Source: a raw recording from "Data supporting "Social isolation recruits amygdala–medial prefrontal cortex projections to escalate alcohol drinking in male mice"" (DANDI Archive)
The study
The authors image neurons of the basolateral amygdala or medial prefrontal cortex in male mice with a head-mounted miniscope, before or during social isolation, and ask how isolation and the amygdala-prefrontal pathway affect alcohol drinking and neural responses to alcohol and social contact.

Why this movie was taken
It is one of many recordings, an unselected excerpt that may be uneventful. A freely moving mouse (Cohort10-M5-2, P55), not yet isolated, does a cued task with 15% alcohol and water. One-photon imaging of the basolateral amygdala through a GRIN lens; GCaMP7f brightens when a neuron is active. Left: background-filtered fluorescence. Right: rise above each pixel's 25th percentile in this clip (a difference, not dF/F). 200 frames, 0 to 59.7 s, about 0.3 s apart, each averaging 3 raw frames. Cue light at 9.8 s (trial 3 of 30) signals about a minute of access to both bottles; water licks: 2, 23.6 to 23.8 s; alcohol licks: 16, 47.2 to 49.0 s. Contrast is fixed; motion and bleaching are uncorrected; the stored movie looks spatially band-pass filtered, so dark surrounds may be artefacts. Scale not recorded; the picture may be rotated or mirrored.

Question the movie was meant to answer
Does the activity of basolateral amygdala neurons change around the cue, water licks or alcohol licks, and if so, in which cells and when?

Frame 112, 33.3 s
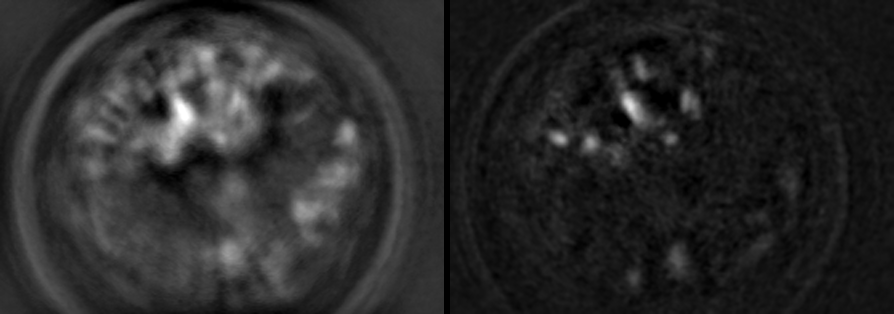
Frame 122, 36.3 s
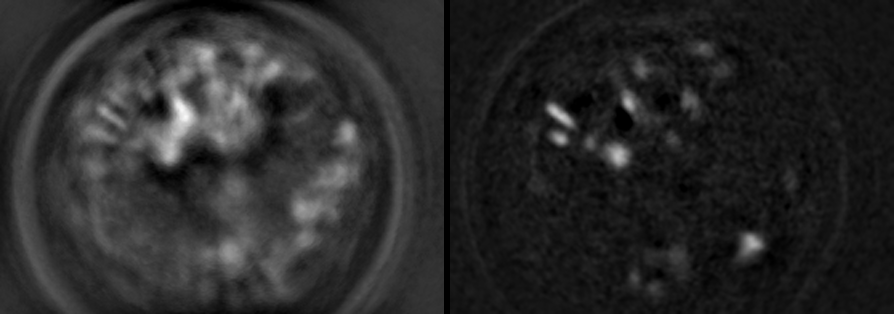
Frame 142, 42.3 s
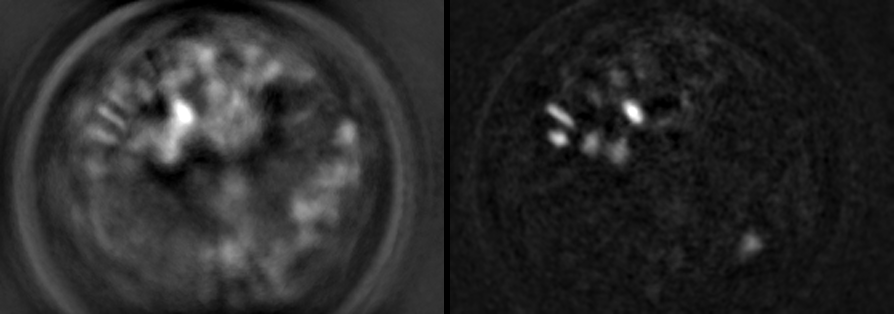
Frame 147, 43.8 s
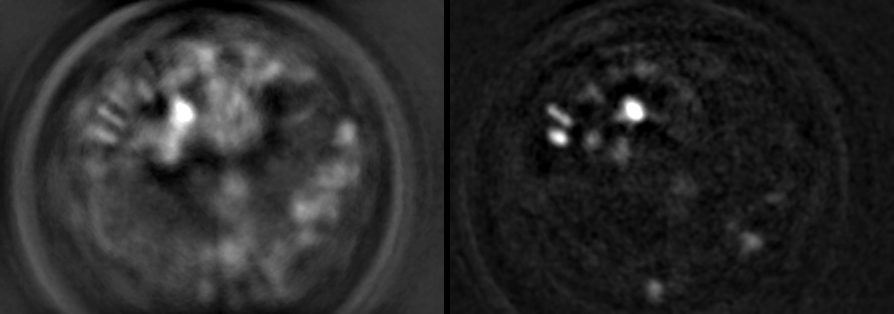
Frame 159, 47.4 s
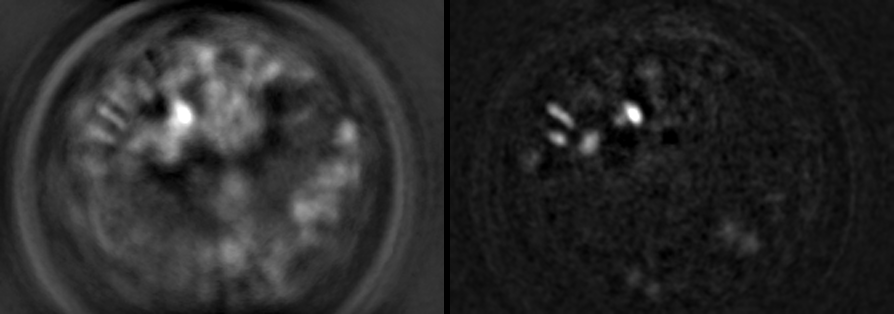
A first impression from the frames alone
Lasting switch of ensemble and of tissue texture at about 32 to 33 s, between the water and alcohol visits. Seen: before about 31 s the leading signals are the cell that led around the cue, the upper pair, the lower compact cell, the outermost cell, the upper-rim cell and the narrow cell. From about 32 to 33 s a different quartet leads: the elongated central cell, inner far-side cell, outer far-side cell and lower-tip cell. The quartet appears together near 33.9 s, again at 42.3 to 44.1 s and again at 53.7 to 59.7 s, while most of the earlier set stays weak. The parallel stripes on the far side of the filtered view also become clearer between 32.4 and 33.3 s and remain so to the end. Inference: this could be a change of behavioural state or place, for example the mouse moving from the water side to the alcohol side. The simultaneous texture change makes a small lasting focus change an equally serious explanation. The notes describe continual turnover but not a step into a recurring group.

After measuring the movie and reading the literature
Different amygdala cells dominate after mid-trial
In one mouse and one trial, the mix of bright amygdala cells changed around 33 seconds, with 8 of 35 measured spots brighter and 12 dimmer afterwards, but similar changes appear in other recordings and nothing recorded shows what the mouse was doing.

What could not be tested comes first. No tracked position was available for this clip and no other trial of this mouse, so neither a behavioural cause nor recurrence near the alcohol bottle was tested. Nothing logged happens at 32-34 s.

What is seen: between the water licks (23.6-23.8 s) and the alcohol licks (47.2-49.0 s), the mix of bright amygdala spots changes. Of 35 spots, 8 are brighter by more than 3 raw units afterwards, 12 dimmer, 15 little changed. The best two-block division falls at 33.6 s with movement regressed out (p=0.001), stands when blur is regressed too, and remains without the named quartet (p=0.01). Average patterns before 31 s resemble each other, those after 34 s resemble each other, and the two groups are anticorrelated.

What speaks against a sharp, coordinated switch: only 5 of 35 spots individually change beyond chance, and none of the quartet; onsets do not bunch (6 of 49 in the window, 9 in another); a 3-s step gives p=0.117, and z-scored the largest step is near 55 s. A plain ramp explains 0.298 of the variance against 0.346 for a step, although the step is still better (p=0.003). The quartet is loose: one member was active earlier, two are uncorrelated, and all four are together in four windows, two of them about a second or less.

The 'texture' is mostly cells. The stripes are two elongated spots, one bright at the start and faded by the end; they explain 55% of local contrast, movement 4%. A focus jump is unlikely: static tissue and lens edge show no blur step, although the measure responds to synthetic blur. But left-rim contrast drifts up, and regressing it removes the split. That happens through its time trend; detrended, it leaves the split in place. Detrending also erased injected steps, so it cannot separate step from trend, and slow tilt remains possible.

Could handling of the data produce it? The 3-frame averaging is far shorter than the change (inference). The excerpt boundaries fix what counts as early and late, and one minute of slow transients easily looks like blocks: 2 of 5 other movies have significant splits, and 4 of 5 prefer a step to a ramp. The 25th-percentile display makes early cells go dark; I avoided it by using the left panel. Band-pass filtering may deepen falls beside bright cells.

Nearest opened work is the source study itself, which reports bout-locked alcohol and water ensembles. State-following amygdala ensembles are already known, from citations only. I call this ordinary ensemble turnover, well described in one trial, cause unknown.

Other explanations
1. Lasting focus shift (about 7%). Against: no blur step; the larger blur event at 14-17 s switched nothing on; split survives regressing blur; right-hand cells keep contrast, 12.24 to 12.20. For: left-rim contrast rises slowly (6.48 to 7.06), its 5-s step at 33 s is at the 88th percentile, and regressing it removes the split, though only through its time trend; lateral shift changes by about 0.46 px between 20-30 and 31-41 s. A slow tilt is not excluded.
2. Independent slow transients and trend (about 40%). For: onset test, 3-s step p=0.117, only 5 of 35 spots individually beyond chance, ramp EV 0.298. Against: split p=0.001, step better than ramp p=0.003.
3. True tissue-texture change (about 10%). Against: stripes are two transient spots, and one was visible at 0-4 s. For: 45% of patch contrast is not explained by their traces.
4. Bleaching (about 3%). Against: spots rise and fall in the same field and some early ones return.
5. Band-pass filtering: dark surrounds of bright cells probably exaggerate some falls near the quartet; not separately measured.

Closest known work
Nearest opened: PMC10984017 (main text read) and PMC13633117 (passages). Same: BLA imaging in this task, with alcohol and water recruiting different cells. Differs: bout-locked averages, not a change between visits. Left as new: only a description of one unaveraged trial.
Gründemann et al. 2019, Science, 'Amygdala ensembles encode behavioral states': not opened, not found in the open collection; known from citation in PMC12614800 and PMC8133778 (both opened, passages). Same: amygdala ensembles follow ongoing behaviour. Differs: behaviour measured there.
PMC8133778 (opened, passages): approach and avoidance ensembles in dorsal periaqueductal grey; other region, tracked behaviour.
PMC3073991 (abstract only): BLA neurons with tonic, slow-onset firing in anxiety tests.
PMC13596657 (opened, passages): BLA ensembles recruited by imposed interneuron rhythms.

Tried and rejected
Library phase-correlation registration failed and was replaced. Circular-shift surrogates called all six movies significant; mirrored surrogates plus motion regression removed three others in raw units. Linear detrending and left-rim regression removed the split, but injected steps were removed too, so neither decides. A four-cell group recurring intact at all stated windows was rejected. Onset bunching was looked for and not found. Searches found no open report of spontaneous amygdala switching in a drinking task.

